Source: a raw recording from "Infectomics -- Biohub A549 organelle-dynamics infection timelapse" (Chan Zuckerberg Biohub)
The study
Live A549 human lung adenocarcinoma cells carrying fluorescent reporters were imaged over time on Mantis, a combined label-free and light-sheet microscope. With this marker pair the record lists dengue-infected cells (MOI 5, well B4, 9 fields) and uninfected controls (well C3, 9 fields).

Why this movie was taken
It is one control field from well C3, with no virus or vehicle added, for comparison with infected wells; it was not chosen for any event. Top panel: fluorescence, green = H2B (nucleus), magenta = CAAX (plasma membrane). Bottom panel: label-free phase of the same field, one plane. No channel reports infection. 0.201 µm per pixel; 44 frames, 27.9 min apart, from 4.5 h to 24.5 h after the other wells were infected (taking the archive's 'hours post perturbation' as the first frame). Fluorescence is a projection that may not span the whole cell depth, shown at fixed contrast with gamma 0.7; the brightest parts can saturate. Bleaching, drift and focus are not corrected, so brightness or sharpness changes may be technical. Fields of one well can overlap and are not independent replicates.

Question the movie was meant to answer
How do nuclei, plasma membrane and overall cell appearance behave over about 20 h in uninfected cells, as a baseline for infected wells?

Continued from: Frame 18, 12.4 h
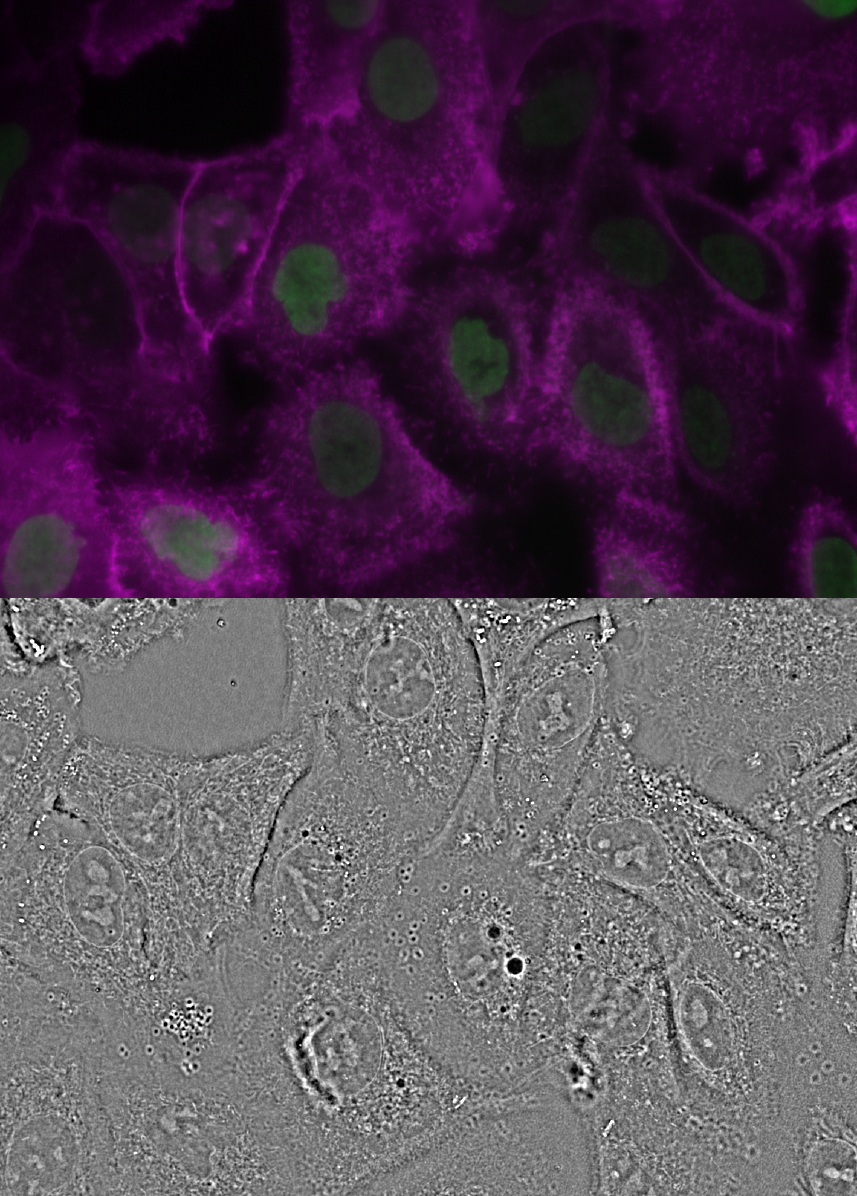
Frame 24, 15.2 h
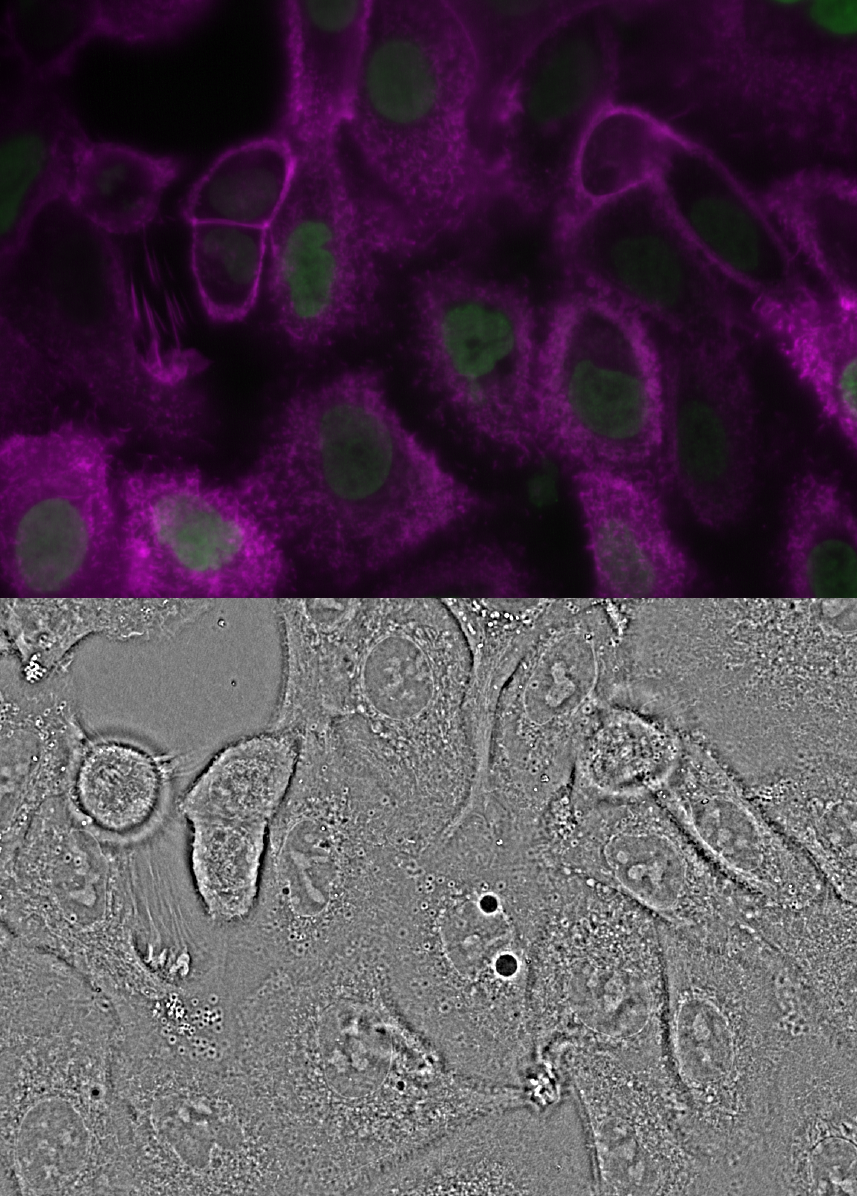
Two neighbouring cells have broken the interphase run, and one has completed the first division filmed here. The right cell of the left-hand pair still had a smooth nucleus at 12.9 h; by 13.3 h it had rounded around condensed, scattered chromosomes, and at 13.8 h two chromatid masses were separating in a pinched, blebbing cell, with a small H2B fragment lagging between them, as fits a chromosomally unstable cancer line. By 14.3 h a CAAX-rich boundary divided two daughters, each with its own nucleus. An actomyosin ring and cortical tension probably drove this. The earlier scattering of its CAAX patch would fit the Golgi unlinking that precedes mitosis in other cells (PMC10941482), though endosomes remain possible. The daughters are already respreading.

Its left partner showed the mottled chromatin of prophase at 14.7 h while still flat. At 15.2 h it is a ball on long retraction fibres, with two unequal H2B masses about 6 µm apart, so it is in mitosis and probably in anaphase.

A CAAX-outlined cell with little H2B also migrated in from the right and compacted against the spindle cell. In the right central cell, both vacuole-like inclusions are now round, while the nucleus has broadened, so its narrowing was reversible. H2B-channel signal reappeared at the moving refractile clump, supporting the debris reading.

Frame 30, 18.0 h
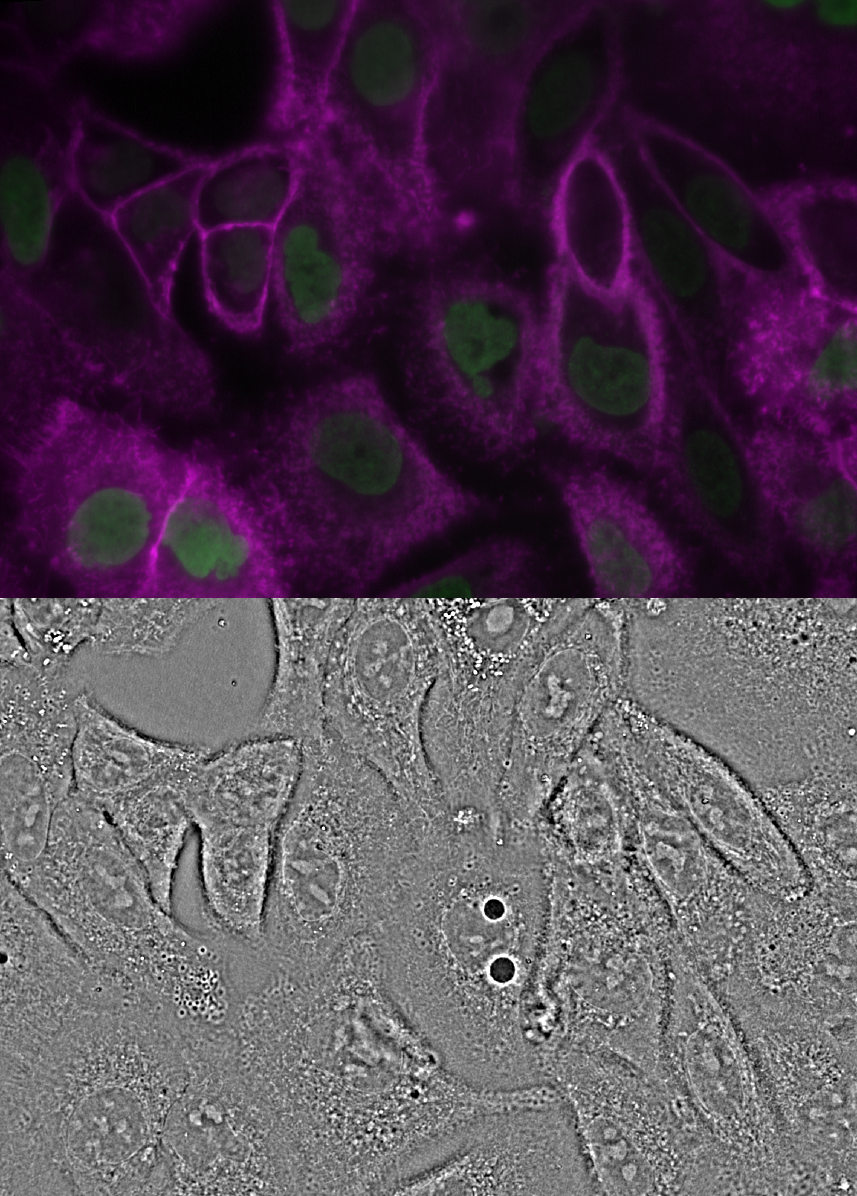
The left partner has completed its division. It became two daughters by 15.7 h, about an hour after prophase chromatin was visible, a pace close to its neighbour's. The upper daughter flattened first. The lower stayed rounded for another hour or so, then spread into a wedge, sending a process down where retraction fibres had remained anchored. Such fibres preserve a memory of the interphase shape in other cells (PMC7614879) and probably guided respreading. The four daughters now form a cohesive cluster with CAAX-lined contacts and interphase nuclei, and the upper-left gap beside them has begun to shrink.

A cell at the lower-right edge also entered mitosis: its chromatin was clumped as in prophase at 15.7 h, it was rounded on retraction fibres at 16.1 h, and a respreading cell with one compact nucleus was there by 16.6 h. A division is likely, with its sister out of view.

The H2B-poor cell on the right slid down against the cell below, trailing fine strands at first, then narrowed. Phase now shows a nucleus in it, so it is an intact cell, probably with little reporter expression.

At lower left, one nucleus moved steadily about 10 µm toward its neighbour while their CAAX boundary sharpened, consistent with a tightening contact, though overlapping membranes could also brighten it. No death is visible.

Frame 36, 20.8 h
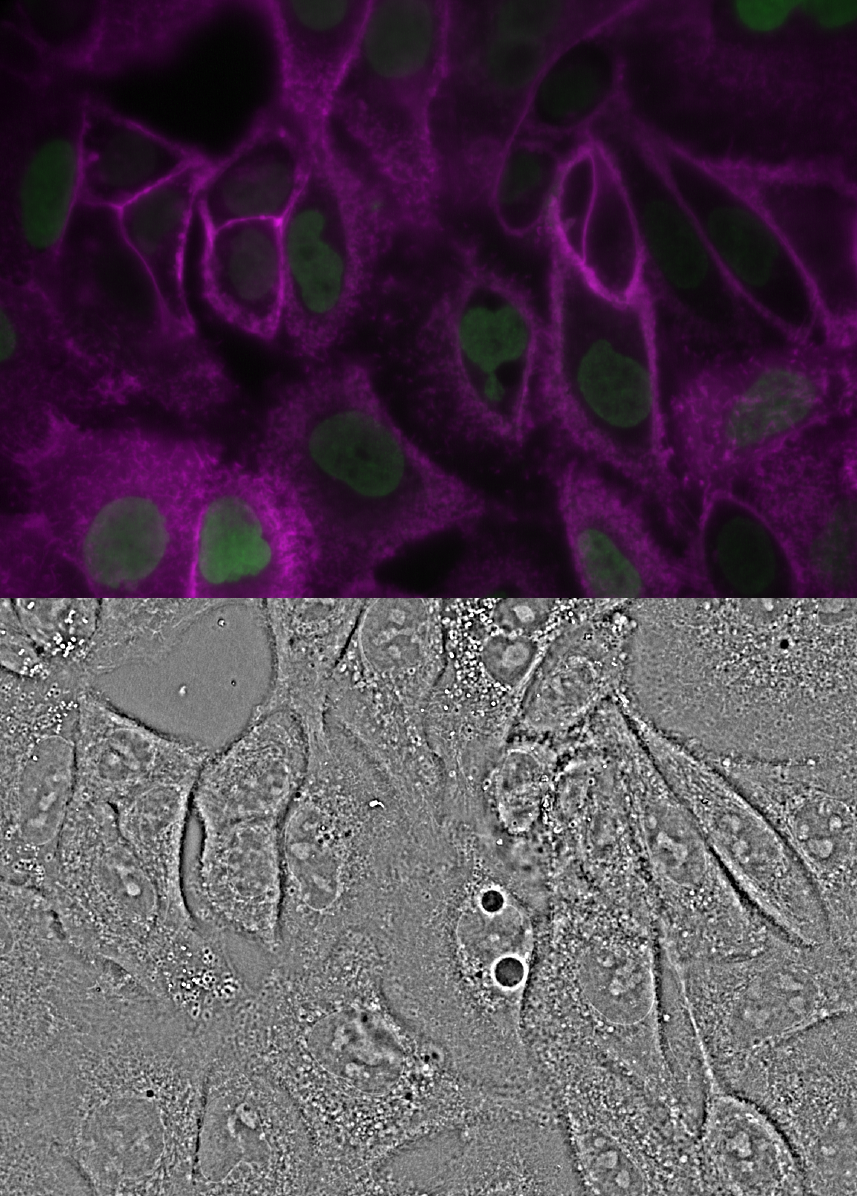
A third division is completed here: the cell near the top, above the H2B-poor cell, was still spread at 18.9 h, had rounded around a metaphase-like plate with a few stray chromosomes by 19.4 h, held two well-separated H2B masses in a blebbing cell at 19.8 h, and by 20.3 h was two CAAX-outlined daughters. Rounding to separation again took about an hour.

A cell entering from the lower edge shrank to a cap on retraction fibres at 18.5–18.9 h, briefly reopening the lower gap, and had respread with a small, bright nucleus by 19.4 h. This also fits mitosis, but its chromosomes were out of view. The upper-left gap shrank by about a quarter.

Beside the new daughters, the H2B-poor cell acquired a CAAX-lined crease from 19.4 h, more likely a fold or overlapping neighbour than cleavage, since it did not round here.

The spindle cell at lower right stalled until about 18.9 h, then carried its nucleus roughly 15 µm away, leaving a long, thin tail, while its CAAX-rich neighbour moved in from the right and its surface signal dimmed, probably by flattening.

The vacuolated cell's nuclear bud now hangs by a narrower neck beside the lower vacuole. The lower-left pair's nuclei moved a few micrometres apart, yet their border persists as a sharp line in phase, so the contact was kept. No death is visible.

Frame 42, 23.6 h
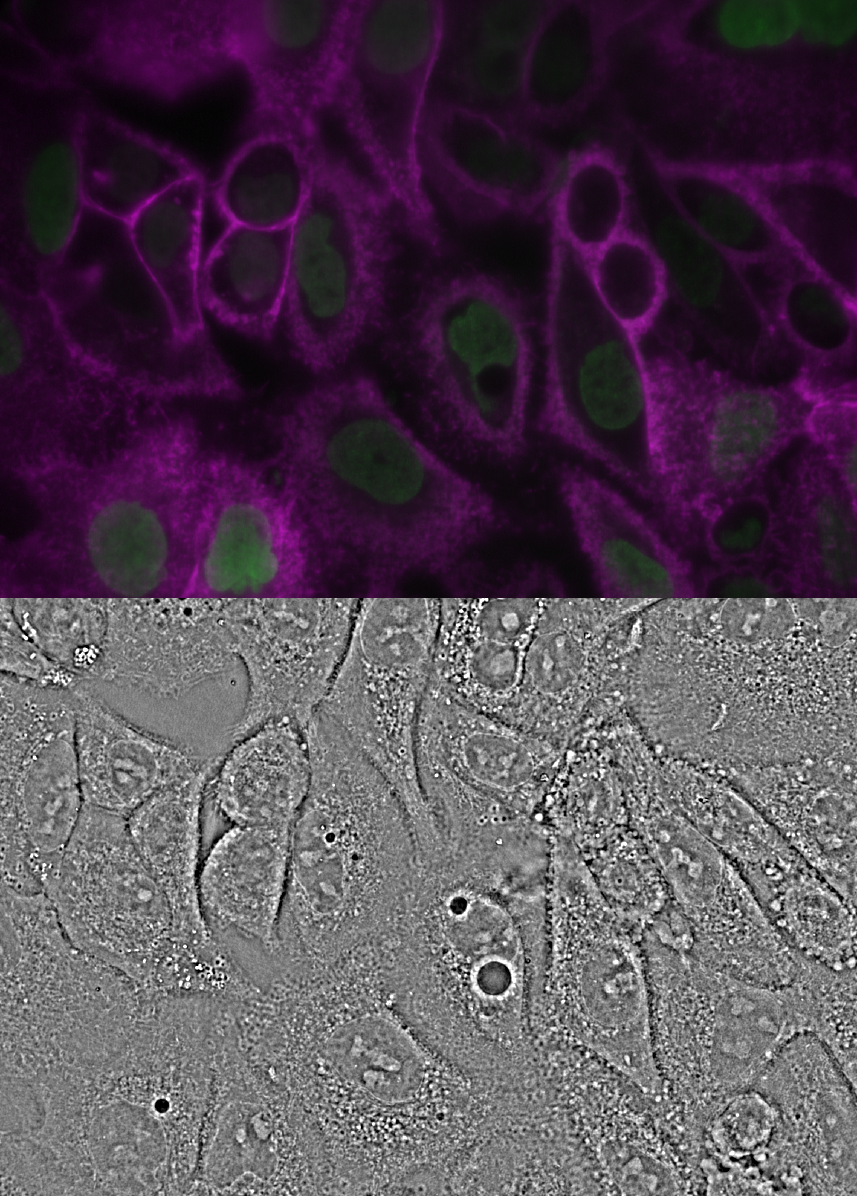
The sheet completes two more divisions, with chromosomes resolved by H2B. The slender cell at the right had a normal nucleus at 21.2 h, condensed, irregular chromosomes at 21.7 h and was two CAAX-outlined daughters by 22.2 h; both are now respreading. The former spindle cell at lower right lost its tail and at 23.1 h rounded around a metaphase-like band of chromosomes. By 23.6 h it has split into a small daughter with compact H2B and a second one partly cut off by the field edge, with blebs along the furrow between them. This is cytokinesis, not apoptosis. Both divisions went from condensed chromosomes to separation in about half an hour.

The H2B-poor cell's crease matured into a boundary between two closed, end-to-end compartments, so my fold reading now looks wrong. They are probably two cells, from an unseen division or an overlapping neighbour sliding apart.

The topmost pair of daughters separated and flattened, while a lamella spread down into the upper-left gap and halved it, from about 410 to 200 µm².

In the vacuolated cell, the lower vacuole swelled, leaving the H2B bud curved around it, while the upper one shrank and moved away. This argues against their fusion; fluid uptake or fusion with smaller vesicles could explain the growth.

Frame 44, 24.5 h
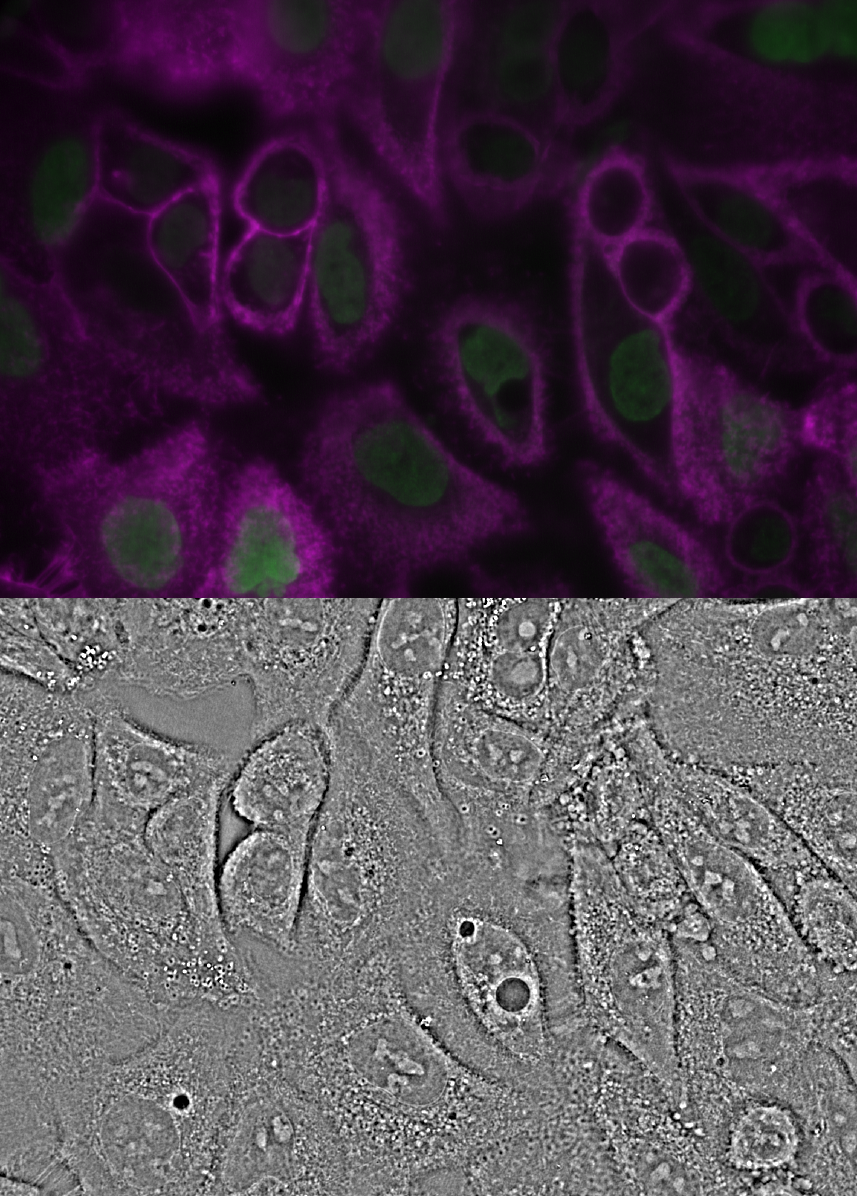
The new daughters at lower right are leaving mitosis. Most blebs have gone, a smooth, round CAAX outline encloses the upper one, and its compact H2B has loosened into a larger, fainter nucleus as chromatin decondenses and the cortex calms after cytokinesis. Its sister stays against it, cut off by the field edge.

In the vacuolated cell, the lower vacuole stopped swelling, yet the nuclear bud beside it thinned to a strand. The upper vacuole kept shrinking. The cell body also narrowed and tapered, so contraction may now be squeezing the nucleus against the lower vacuole.

The upper-left gap narrowed a little further, while a fringe of fibres at lower left suggests edge retraction there.

A CAAX rim now closely surrounds an interphase nucleus near the top, so the H2B-poor "compartments" might be rimmed nuclei instead of whole cells; phase shows a nucleus-sized oval in the upper one.

The uninfected baseline therefore includes repeated division, gap closure by turbulent edges and vacuolation, without confirmed death.

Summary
A549 cells form a loose sheet that balances protrusion, contraction and adhesion while individual cells divide. Ruffles, probably driven by Rac and Arp2/3 (not labelled), probed free edges from 5.0 h. Single ruffles came and went, but the sheet gained ground: the upper-right gap was nearly sealed by 12.4 h, the upper-left gap shrank steadily from about 16 h, and the lower gap narrowed in steps. It briefly reopened at 18.5–18.9 h, when a cell at its margin rounded.

Chromatin stayed in interphase form until about 13 h. Five divisions were then completed, at about 14.3, 15.7, 20.3, 22.2 and 23.6 h (the last with one daughter cut off by the field edge), and H2B shows condensed chromosomes in each. A prophase-like cell at 15.7 h and a rounding cell at 18.9 h, both at the field edge, probably divided too. Cells took roughly half an hour to an hour from rounding to separation, then respread slowly; the left-hand daughters remained a compact, CAAX-lined cluster at 24.5 h.

One cell had small inclusions at its nuclear edge from about 6.8 h, which grew into round vacuole-like bodies that deformed its nucleus. Fine granular cytoplasm and nucleoli persisted in most cells, and no death was confirmed.

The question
The movie answers it partly. Uninfected nuclei mostly keep their interphase form, including lobes and buds, apart from mitosis (6.4, 9.6 and 18.0 h). The plasma membrane ruffles, retracts and outlines rounded mitotic cells and their daughters (6.4, 9.6, 18.0 and 24.5 h). Phase shows a persistent sheet with granules, debris and occasional vacuoles, so none of these alone would indicate dengue infection.

The 4.5 h CAAX signal is unusable because of striping. H2B and CAAX dim in parallel in another control field and in an infected field, so this is mainly technical, probably bleaching; the change from punctate to smooth CAAX may reflect focus. One field gives no rates, and this movie alone cannot show a viral effect.

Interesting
1. The nucleus deforms around a growing vacuole-like inclusion: it notches at 9.6–12.4 h, and its bud thins to a strand by 24.5 h, beside a vacuole that grew to roughly 7 µm. The vacuole may press on a weak lamina. I am fairly confident of the association, less of the cause. Lamin and LAMP1 or lipid-droplet labels, plus blocking vacuole growth, would test it. A smaller dark inclusion that enlarged beside a lower-left nucleus by 24.5 h suggests this is not unique.

2. Two neighbours separated about 1.4 h apart, at 14.3 and 15.7 h. They could be sisters with inherited cycle timing, or it could be chance; confidence is low. The first left a small H2B fragment between its separating chromatids at 13.8 h, a possible lagging chromosome. Lineage tracking with FUCCI across many pairs would test the timing.

3. A CAAX patch grew beside one nucleus, split into clusters by 8.7 h and dispersed to puncta by 12.4 h, before that cell rounded at 13.3 h. This could be the Golgi unlinking that precedes mitosis (PMC10941482) or endosome redistribution. Confidence is low, since only one cell showed it, the splitting began about five hours before rounding, and a dorsal fold remains possible. Golgi and Rab11 markers with a cell-cycle reporter would separate these.

